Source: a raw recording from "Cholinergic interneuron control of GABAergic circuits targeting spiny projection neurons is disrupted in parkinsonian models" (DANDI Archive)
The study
The authors compare striatal circuits of healthy and Parkinson's-model mice in brain slices, asking how cholinergic interneurons, which release acetylcholine, influence GABAergic interneurons that regulate spiny projection neurons.

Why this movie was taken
It is one of many repeated trials, in control and model mice, measuring electrically evoked acetylcholine release. This is model mouse 2, slice 3, field 2, trial 2 (male C57BL/6; file keywords include dopamine depletion; the session ID lists no drug). Striatum in a live 280 µm sagittal slice was imaged by two-photon at 920 nm. GRAB-ACh3.0 is a membrane sensor that brightens on binding extracellular acetylcholine. Left: fluorescence, fixed contrast. Right: dF/F against the 3 s before the pulse, black -20% to white +150%, the same scale in every clip. The scanned disc is 50 µm across (0.13 µm pixels, enlarged 3x); corners and central dot are unscanned. 212 frames, about 0.05 s apart, run 0 to 10.84 s. One electrical pulse is logged at 4.95 s, from a bipolar electrode outside the field. Smoothing over 3 frames blurs timing slightly, spatial smoothing removes fine detail, and fine flicker is photon noise. Motion and bleaching are uncorrected; orientation may be rotated or mirrored. No structures are labelled.

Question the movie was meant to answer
Does extracellular acetylcholine signal change around a single pulse in this field, and if so when, where, how much and for how long?

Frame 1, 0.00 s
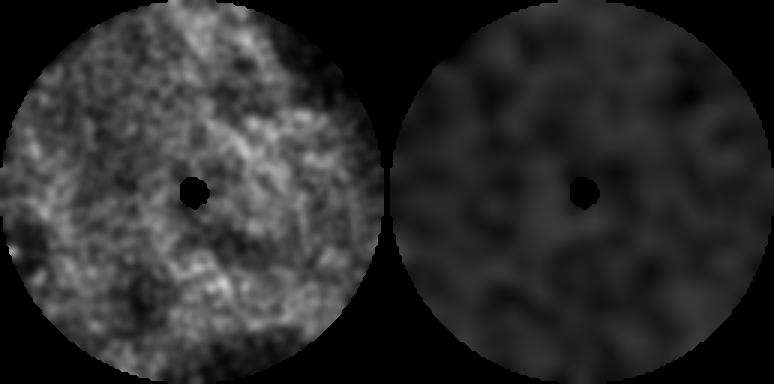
The striatal neuropil here is a dense mesh of dendrites, axons and glial processes, mostly belonging to spiny projection neurons. Its acetylcholine comes mainly from cholinergic interneurons, only 1-2% of striatal neurons, whose axons branch enormously and are known to fire spontaneously in slices. Released acetylcholine acts on nicotinic receptors, including those on GABAergic interneurons and dopamine axons, and on muscarinic receptors, until acetylcholinesterase destroys it. Dopamine normally restrains these cells through D2 receptors, so dopamine depletion could alter release or its control. The coming pulse will test this by exciting local cholinergic axons, probably directly and perhaps through other fibres.

For now the tissue is at rest, almost 5 s before stimulation. GRAB-ACh3.0 fills membranes too fine and crowded to resolve, giving a mottled glow, while sensor-poor patches several to over 15 µm across are probably cell bodies, vessels or myelinated bundles. That brightness mixes sensor expression with any bound transmitter, so it cannot reveal absolute acetylcholine tone. dF/F lies close to zero everywhere, with shallow patches that photon noise can explain, including around the unscanned centre; no local release event stands out.

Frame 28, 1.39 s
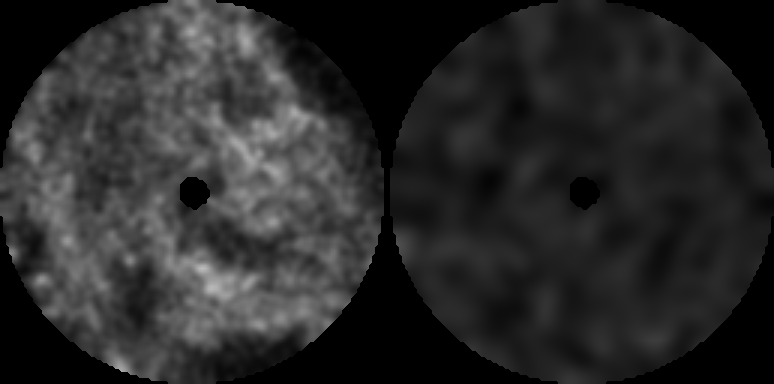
Acetylcholine signalling in this patch of striatum stays at a steady resting level, with no spontaneous release event that stands out. In other preparations GRAB-ACh3.0 brightens within about 0.1 s and takes several tenths of a second or more to dim, so a sizeable transient should hold its place for several frames. The faint dF/F patches instead vanish or move to new sites within 0.2-0.3 s, as photon noise would, and the sensor-poor profiles and bright neuropil between them hold their positions.

This does not mean the cholinergic axons are silent. Interneurons firing out of step, with acetylcholinesterase clearing each release quickly, could give a constant background that dF/F subtracts away, and single-bouton events may be too small or brief to detect. The field as a whole sinks slowly, from about 3-4% above the later baseline at the start to about 1% now. So smooth and shared a fall is what bleaching of the sensor would give, although a small decline in tone would look the same.

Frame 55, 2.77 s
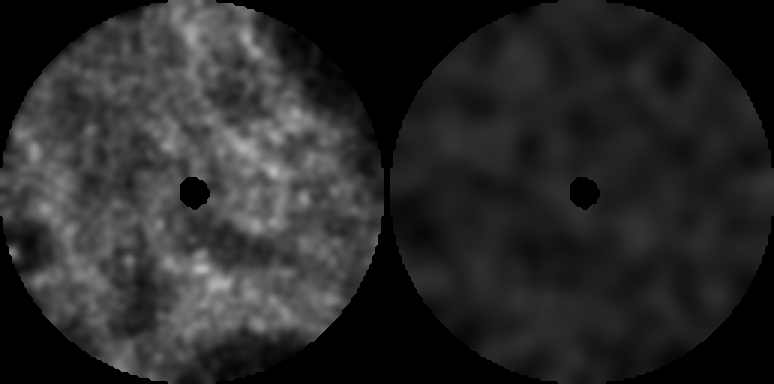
The striatal patch stays at rest, with no sign of cholinergic axons releasing acetylcholine together. The faint dF/F patches still change place from one sampled moment to the next, and none brightens and then fades at a fixed site. The sensor-poor profiles keep their positions and outlines, so the slice is stable enough for a later rise to be read as a sensor response rather than movement.

In living animals, striatal acetylcholine rises and dips as thalamic, cortical and dopamine inputs act on the interneurons together, and slicing cuts many of these fibres. Dopamine loss need not quieten what remains: in other dopamine-depleted slices, cholinergic interneurons were hyperactive, with bursts and silences, and often joined peaks of shared network activity (PMC9485566). No shared event reaches the sensor here, so any such bursts are absent, too local or too weak during this short stretch. From about 2 s these frames help define the dF/F baseline, so their average near zero is partly built in; the absence of brief, lasting-in-place deviations is the more useful evidence.

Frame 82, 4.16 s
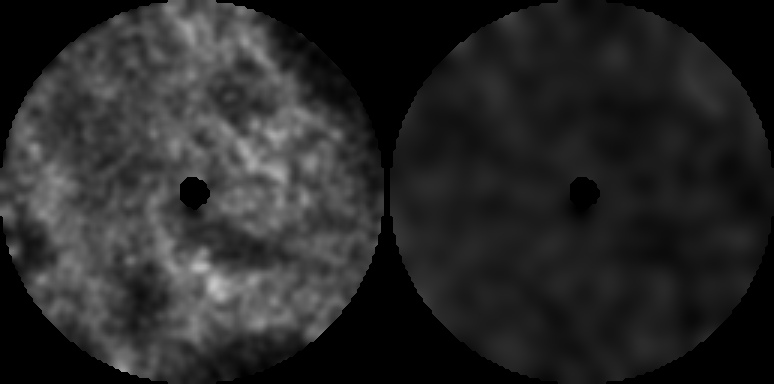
Acetylcholine signalling in this patch still shows neither a surge nor a sustained dip, with under a second left before the pulse. A dip would matter too: if the interneurons paused together, acetylcholinesterase would clear the background transmitter and the sensor should dim broadly for several tenths of a second. Here a narrow darker dF/F band near the centre at about 3 s is gone by 3.24 s, and later dim spots, including one at the right rim near 4.0-4.1 s, last no longer, so noise explains them better. A pause could still go unseen if little of the sensor is occupied at rest.

The quiet also bears on the coming test. A recent synchronous burst could leave boutons with fewer ready vesicles, or hold them down through muscarinic autoreceptors, although autoreceptor function on these interneurons is reported to be reduced after dopamine loss (PMC11578179). With no large release seen so far, the boutons are probably not depressed by such a burst, though ongoing unsynchronised firing may keep some of them partly depressed.

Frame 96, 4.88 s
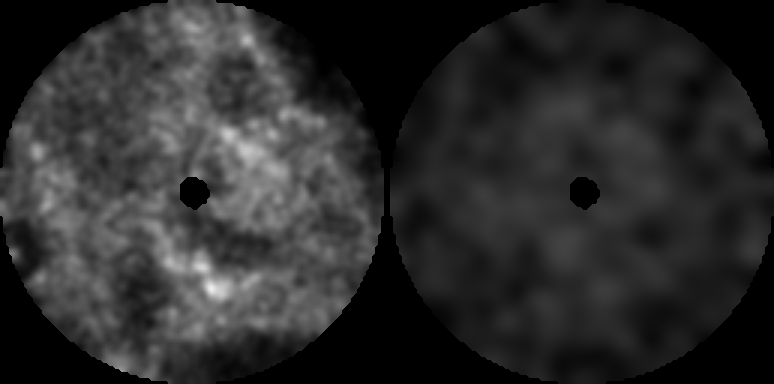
The cholinergic axons have probably just begun their response to the pulse: through 4.78 s the neuropil stays at rest, then at 4.88 s GRAB-ACh3.0 brightens modestly over a broad region around the centre, roughly 10-20% dF/F by eye. The rise is wider and more coherent than the earlier flicker. It appears slightly before the logged pulse, but averaging over 3 frames can pull the first post-pulse signal backward, so it need not be spontaneous release, though this frame alone cannot exclude that.

A pulse would open sodium channels in nearby axons, and calcium entry at their boutons would release acetylcholine within milliseconds; the sensor then follows more slowly. The central emphasis may not mark a release hotspot. The disc with an unscanned centre suggests a spiral scan, so the centre may simply have been sampled after the pulse and the rim before it. The next frames should separate these possibilities.

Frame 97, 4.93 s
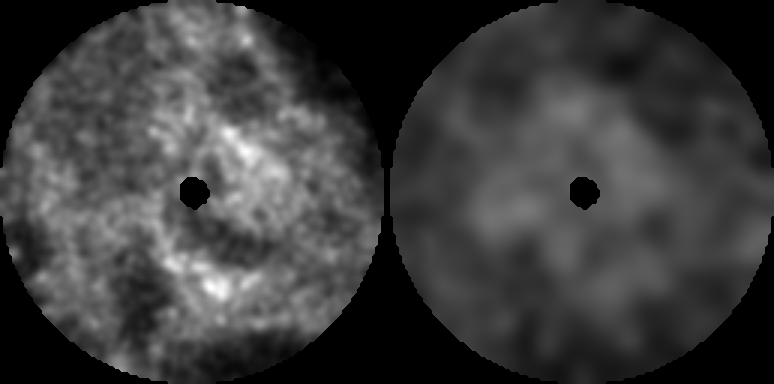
The neuropil is now in the rising phase of a shared acetylcholine response. Within one frame, GRAB-ACh3.0 climbs from about 13% to about 40% dF/F across the inner part of the field (mostly 30-50%), and the same region stays bright and strengthens, unlike the earlier flicker. Fluorescence itself brightens in neuropil whose outlines have not moved, so sensor binding explains this better than tissue shift.

So broad a rise suggests many boutons releasing together, with transmitter spreading through the extracellular space between them. Brighter patches may lie nearer active boutons, but noise could also produce them.

The rim is only starting to rise, at about 13%. If each spiral scan runs from rim to centre, the scan during the pulse would catch release only in its inner part, and smoothing would carry that backward into these frames. That favours an evoked response over spontaneous release. Recordings of other fields and mice on the same pulse schedule begin centre-first in the same frame, as scan timing would require.

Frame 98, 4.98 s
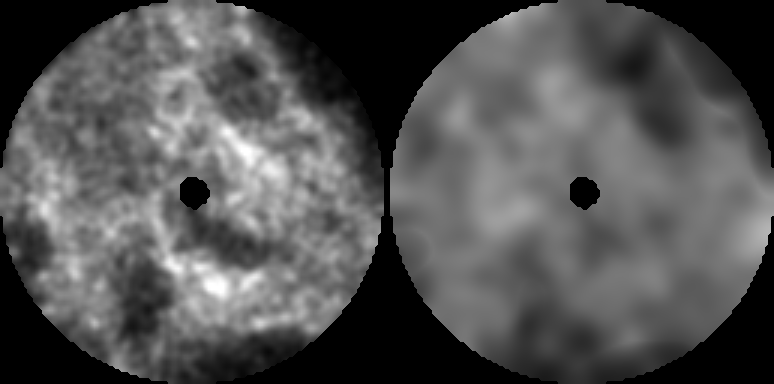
The acetylcholine response now fills almost the whole patch, because the outer neuropil has caught up with the centre. GRAB-ACh3.0 at the rim climbs from about 13% to about 43% dF/F in one frame, reaching 60% or more in places, while the central neuropil rises more modestly from about 41% to 59%. This catch-up supports the scan-timing explanation for the earlier central emphasis and weakens the idea of a central hotspot or a wave spreading outward. Cholinergic axons branch so densely that one pulse probably recruited boutons throughout these 50 µm almost together.

The response is not uniform. It stays at about 10-20% in a zone some 16 µm long that takes in the upper-right profile and its bright border, and is also low near the bottom. Much of that zone fluoresces as strongly at rest as the surrounding neuropil, so lack of sensor cannot explain it. Sensor held inside a cell body or process, away from extracellular acetylcholine, is a likely reason; sparse release sites or background light are others. The darkest areas cannot be judged well, because dF/F is damped where light is scarce. Whether this is the peak is not yet clear.

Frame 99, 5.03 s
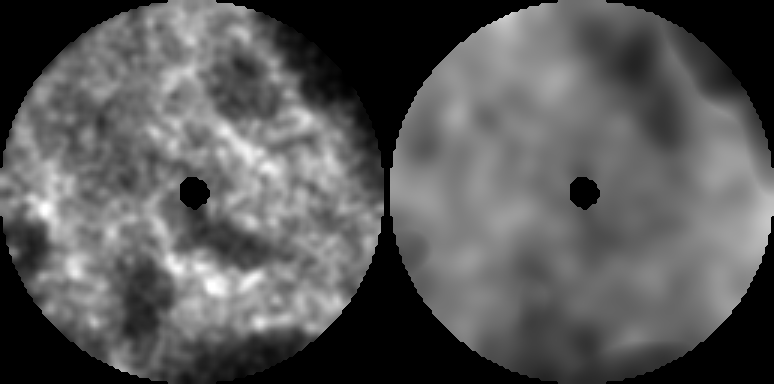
The acetylcholine response is near its crest in this patch, and the centre and edge are now at different stages. In the outer neuropil GRAB-ACh3.0 is still climbing, most clearly toward the right, where much of it goes from about 55-65% to 70-85% dF/F and reaches about 100% at the edge. Around the centre the sensor has levelled off or dipped slightly, to about 45-60%.

Scan timing can explain part of this, since the rim's 3-frame average has only now filled with post-pulse scans, while the centre's filled one frame earlier. The edge's higher level could also mean denser boutons or less background light there, and noise is greatest at the margin.

Acetylcholinesterase is probably already hydrolysing the free transmitter. What remains of the brightness reflects both transmitter not yet cleared and sensor molecules that have not yet let go, and this trace cannot separate them. In other slices, a drug that inhibits acetylcholinesterase lengthened single-pulse GRAB-ACh3.0 signals (PMC13449880), so clearance does shape them. The upper-right profile still responds weakly, which makes its low signal a lasting local feature, not a late start.

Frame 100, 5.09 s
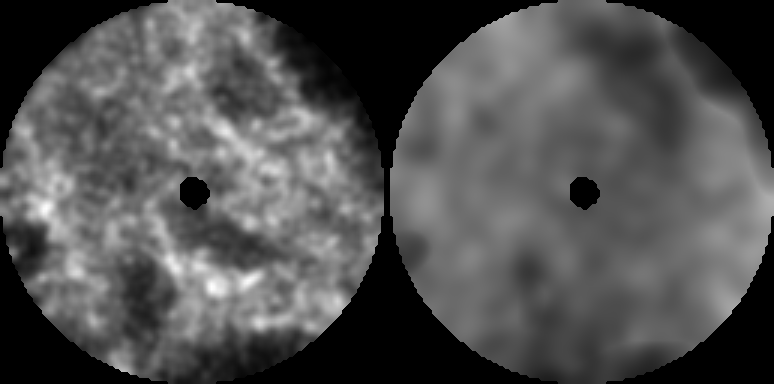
The acetylcholine response has passed its crest and begun to decline, only about 0.1-0.15 s after the logged pulse. Across the central neuropil GRAB-ACh3.0 falls from about 50-60% to 40-50% dF/F, and brighter patches left of centre fall from about 75% to 60%. Because this drop is broad and continues the centre's earlier levelling, it is more convincing than flicker. The right edge still holds roughly 70-90%, probably partly because its smoothed signal crested a frame later.

A decline this early suggests that the pulse triggered one brief, shared release without strong continuing output. Acetylcholinesterase and diffusion would lower free transmitter, letting sensor molecules unbind; the sensor's own off-rate probably makes the fading slower than true clearance. Signal is lowest, about 5-20%, in the weakly responding zone around the upper-right profile, in the dark corner beside it and along the bottom. The sensor-poor profile below and left of centre responds more than these, at about 25-35% on average, so a sensor-poor outline does not by itself mean a missing response.

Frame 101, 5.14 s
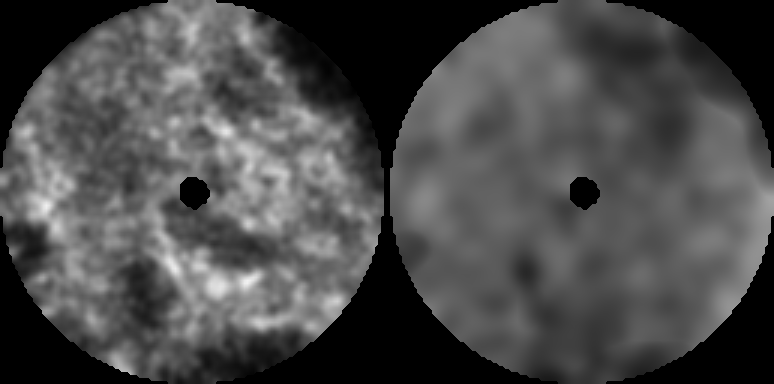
The acetylcholine response is now declining across the whole patch, including the outer neuropil that crested last. GRAB-ACh3.0 in the left half falls from roughly 50-60% to 40-50% dF/F by eye, the central neuropil eases to about 35-45%, and the right margin slips but still holds about 60-75%. The rim following the centre downward about a frame later fits the scan-timing explanation, while its higher level may reflect a real local difference or less background light.

No second rise interrupts the fall, so there is no sign that the pulse recruited a further round of synchronous release. Vesicle depletion or autoreceptor inhibition could contribute, but one brief release followed by clearance is enough to explain it. Nicotinic receptors on GABAergic interneurons probably saw a shorter acetylcholine pulse than this sensor trace. A brighter spot near the left margin persists, but adjacent smoothed frames share data, so it is not yet a secure release site.

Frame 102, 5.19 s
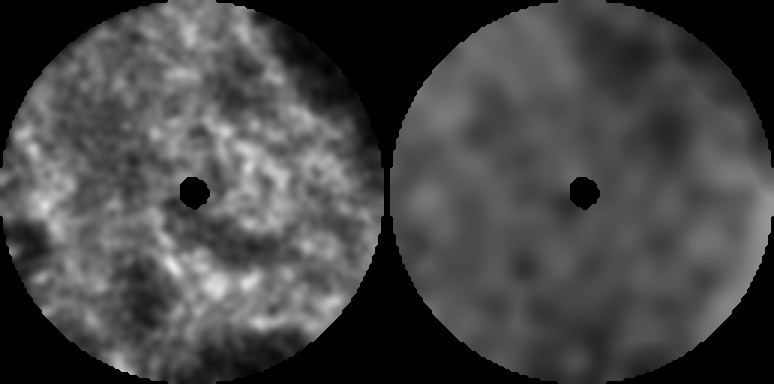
The acetylcholine signal keeps fading throughout the patch, about 0.24 s after the pulse, with no renewed release to interrupt it. GRAB-ACh3.0 slips from roughly 40-50% to 35-45% dF/F by eye in the left neuropil and to about 30-40% around the centre, while the right margin still holds about 55-70%. The centre is now near half its crest. Bright and dim areas fall together and broadly keep their ranking, suggesting similar clearance and sensor unbinding across these 50 µm, without a locally sustained source.

The brighter spot near the left margin dims with its surroundings but stays in place; overlapping averages still prevent calling it a release site.

In dopamine-intact striatum, evoked dopamine can follow release by pausing cholinergic interneurons through D2 receptors. Depletion would probably weaken that pause, but the sensor is still well above baseline, so any later dip cannot yet be judged.

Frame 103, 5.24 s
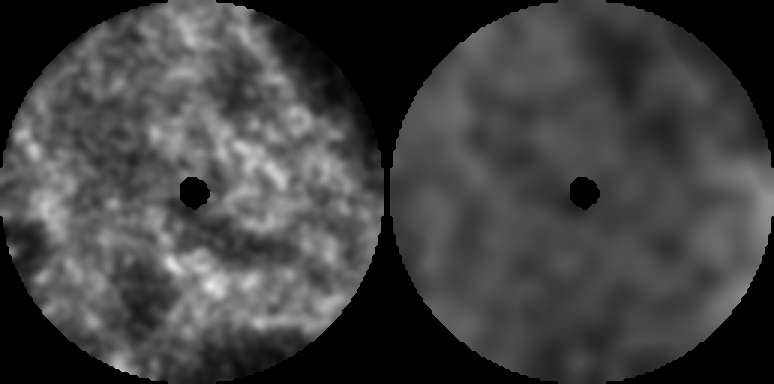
The acetylcholine signal keeps fading about 0.29 s after the pulse, still with no second release. GRAB-ACh3.0 eases from roughly 35-45% to 30-35% dF/F in the left neuropil and to about 26% around the centre, so the field has now lost half its crest. The central loss per frame is smaller than just after the crest, as expected when a shrinking pool of occupied sensors unbinds. How much of the tail is acetylcholine still reaching receptors cannot be read directly. The sensor alone does not fix its length, since the same sensor fades nearly twice as fast in a control field from this study.

The brighter spot near the left margin loses contrast and merges into a broader patch, weakening the case that it marks a release site. The right edge is now beginning to lag: it keeps about 57% of its crest while the rest of the field keeps 50%. Scan timing cannot explain a lag this late, and a purely larger response would fall in proportion, so slower clearance, repeated rebinding or margin noise are the remaining candidates.

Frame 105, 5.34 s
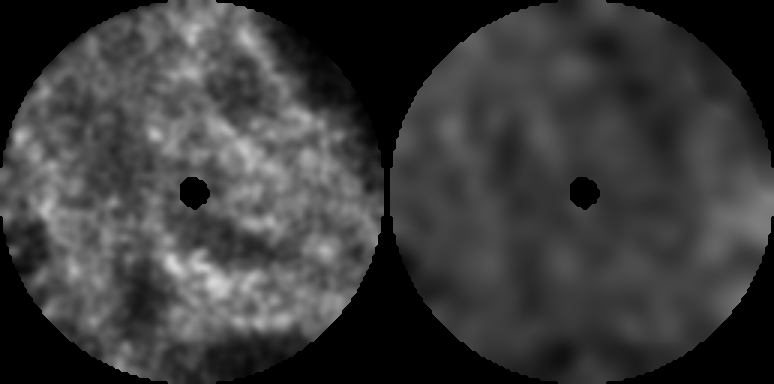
The acetylcholine signal is still draining away about 0.39 s after the pulse, and no renewed release interrupts the fall. GRAB-ACh3.0 slips to roughly 15-25% dF/F around the centre, about a third of its crest, and to about 20-30% in the left neuropil. The right side averages about 35%, with 50-60% at its outermost edge, and has kept 46% of its crest against 37% elsewhere. Extra boutons, more sensor or less background light would raise the response without stretching it, so this growing lag points more toward locally slower clearance, though noise is greatest at the margin.

At the lower left margin, dF/F drops to near zero over the small sensor-poor profile. With so few photons there, this is probably noise rather than a local fall in acetylcholine below its resting level.

The receptors probably divide this brief signal by speed: nicotinic currents on GABAergic interneurons should be mostly over, while muscarinic G-protein signalling, known to be slower, could still be developing. Neither is measured here.

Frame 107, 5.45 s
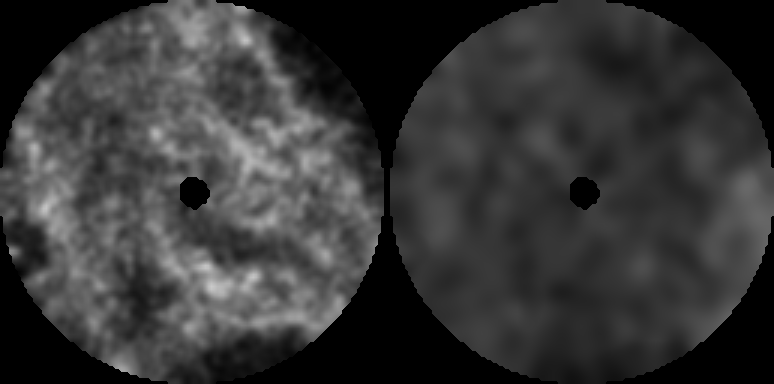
The acetylcholine signal is in its shallow tail about 0.5 s after the pulse, still above rest but with no renewed release. GRAB-ACh3.0 eases to roughly 12-20% dF/F around the centre and 15-25% in the left neuropil, only a few percent below the previous moment. The right side declines too, to about 30% on average and 40-45% at its edge, so transmitter there is also draining and not being held up by continued release. In proportion, however, its lead is widening: it has kept 38% of its crest against 27% in the rest of the field. A larger response fading at the common rate would not do this.

At the lower left margin, the sensor-poor profile returns from near zero to about 10-15%, supporting the view that its earlier drop was noise. The small brighter patches in the left neuropil fade or shift, so none yet marks a lasting source.

The interneurons' own pacemaking may be resuming or briefly suppressed, but this residual sensor signal would hide modest changes in tone. A pause would show clearly only if the signal later fell below baseline.

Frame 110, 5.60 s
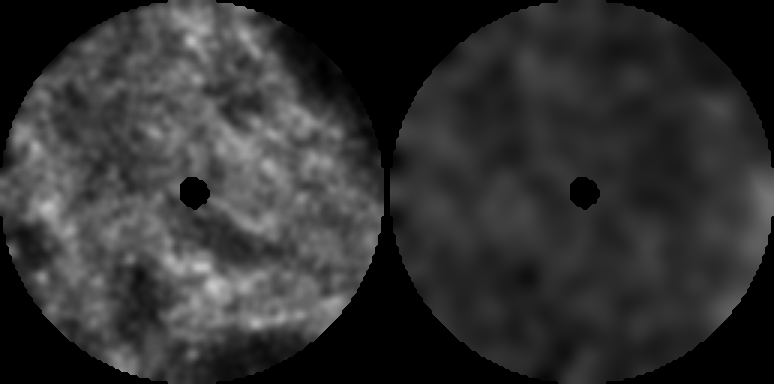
The acetylcholine response is now close to rest across most of the patch, about 0.65 s after the pulse, and no renewed shared release has appeared. GRAB-ACh3.0 has eased to roughly 5-15% dF/F in much of the neuropil, only slightly below the previous moment, so most occupied sensors have probably already unbound. The right edge has narrowed to a bright rim but still reaches about 40-50% in places, and the right side as a whole keeps about a third of its crest while the rest keeps a sixth. The tissue has shifted sideways by no more than about 0.1 µm since before the pulse, so lateral movement is an unlikely cause; a small focus change or margin noise remains possible beside slower clearance.

A patch left of the centre stays near 20% while its surroundings dim, but it is no stronger than the neighbouring flicker and does not establish local release. Scattered spots near or below zero are equally patchy. They do not show a shared pause of the interneurons, which should instead lower the signal broadly below baseline.

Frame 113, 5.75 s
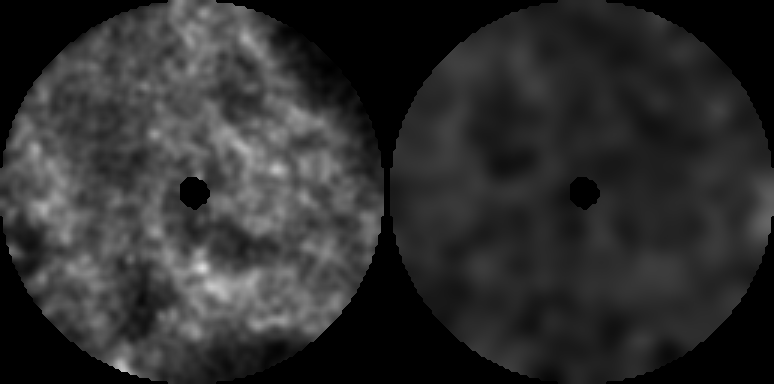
The patch is approaching its resting acetylcholine signal about 0.8 s after the pulse, with most of the neuropil at roughly 0-10% dF/F. By eye the field looks much as it did before the pulse, but its average is still about 6% above baseline, roughly a tenth of the crest and far above the field-wide noise of under 1%. Some transmitter is therefore still present, or some sensor still occupied, throughout the neuropil.

The patch left of the centre that had stayed near 20% is gone by the next frame, and a brief brighter spot right of and below the centre spreads and fades within about 0.1 s. Neither behaves like continuing release. A small area up and left of the centre dips just below zero over the last two frames, but these share data and its surroundings do not follow, so this is not a shared interneuron pause.

The right side falls to about 14% on average, with 35-45% left only in a small part of the rim, and remains the slowest area to recover. A deep, broad undershoot would now be noticeable, but a shallow one would still be covered by this residue.

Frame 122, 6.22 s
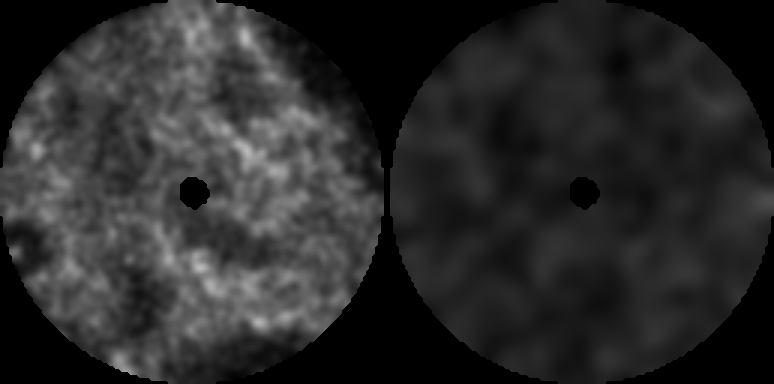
Acetylcholine signalling across most of the patch is almost back to its resting range by about 1.0-1.3 s after the pulse. GRAB-ACh3.0 in the neuropil settles from about 6% to 2% dF/F without renewed shared release. Because the baseline has been sinking slowly since the start, as bleaching would make it, the true remainder is probably nearer 3-4%. The response falls roughly exponentially, with a time constant of about 0.37 s across the field. The right side is slower at about 0.5 s, and its rim shrinks to a small patch near 20-30%, so even the slowest area is recovering.

No broad undershoot follows, which argues against a long, synchronous pause that strongly lowers acetylcholine. A shorter pause could have been hidden beneath the sensor's decay, and low resting occupancy would mask even a later one, so this does not show that dopamine depletion abolished pausing.

An area up and left of the centre is patchily 5-10% below baseline from 6.06 s to 6.22 s. Patches as deep and as long appeared elsewhere during rest, so noise is enough to explain it.

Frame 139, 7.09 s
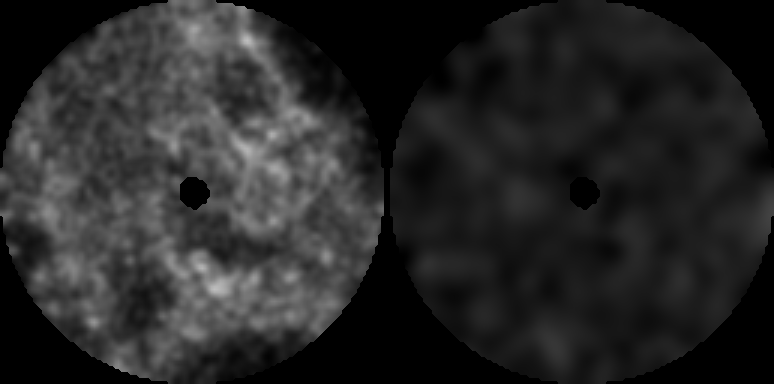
The cholinergic axons show no further shared release from about 1.3 to 2.1 s after the pulse, and the last of the acetylcholine signal disappears. GRAB-ACh3.0 slips from about 1% to about 2% below zero dF/F. Most of that slide continues the slow fall present before the pulse, which fits bleaching. Measured against it, a remainder of 2-3% fades to nothing by about 6.7-7 s, without the clear dip and recovery expected of a synchronous interneuron pause. A field-wide dip of more than about 1% lasting a few frames should have shown.

The dim area up and left of the centre lasts until 6.37 s, then breaks up and shifts, so it was not a lasting local loss of acetylcholine. The right-rim patch fades by 6.78 s; its faint return at 7.09 s is within the flicker of that margin.

A resting signal does not mean the boutons have recovered. Their vesicles or autoreceptor state could still limit a second release, and only a second pulse could test that here.

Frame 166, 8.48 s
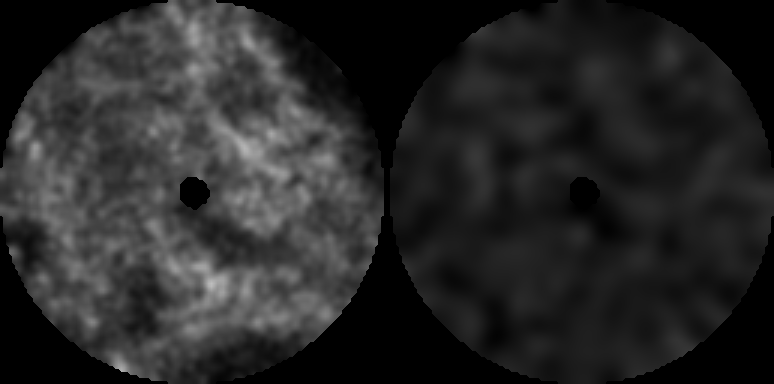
The cholinergic axons stay without any visible shared release from about 2.1 to 3.5 s after the pulse, and acetylcholine signalling remains in its resting range. GRAB-ACh3.0 averages about 2-3% below 0% dF/F, close to where the slow decline seen before the pulse would have carried it. This gives no sign of a separate loss of tone, although bleaching and a small, gradual fall in acetylcholine cannot be told apart here.

In other work, interneurons can fire a rebound burst after a synchronous pause. No broad late rise appears, so a strong, shared rebound is unlikely here, while weak or scattered firing would go unseen. A small dim spot up and left of the centre at 8.01-8.22 s is gone by 8.48 s, when another appears beside the centre; both resemble the resting flicker. The right side is now level with the rest of the field to within a few percent, so whatever slowed its recovery has ended.

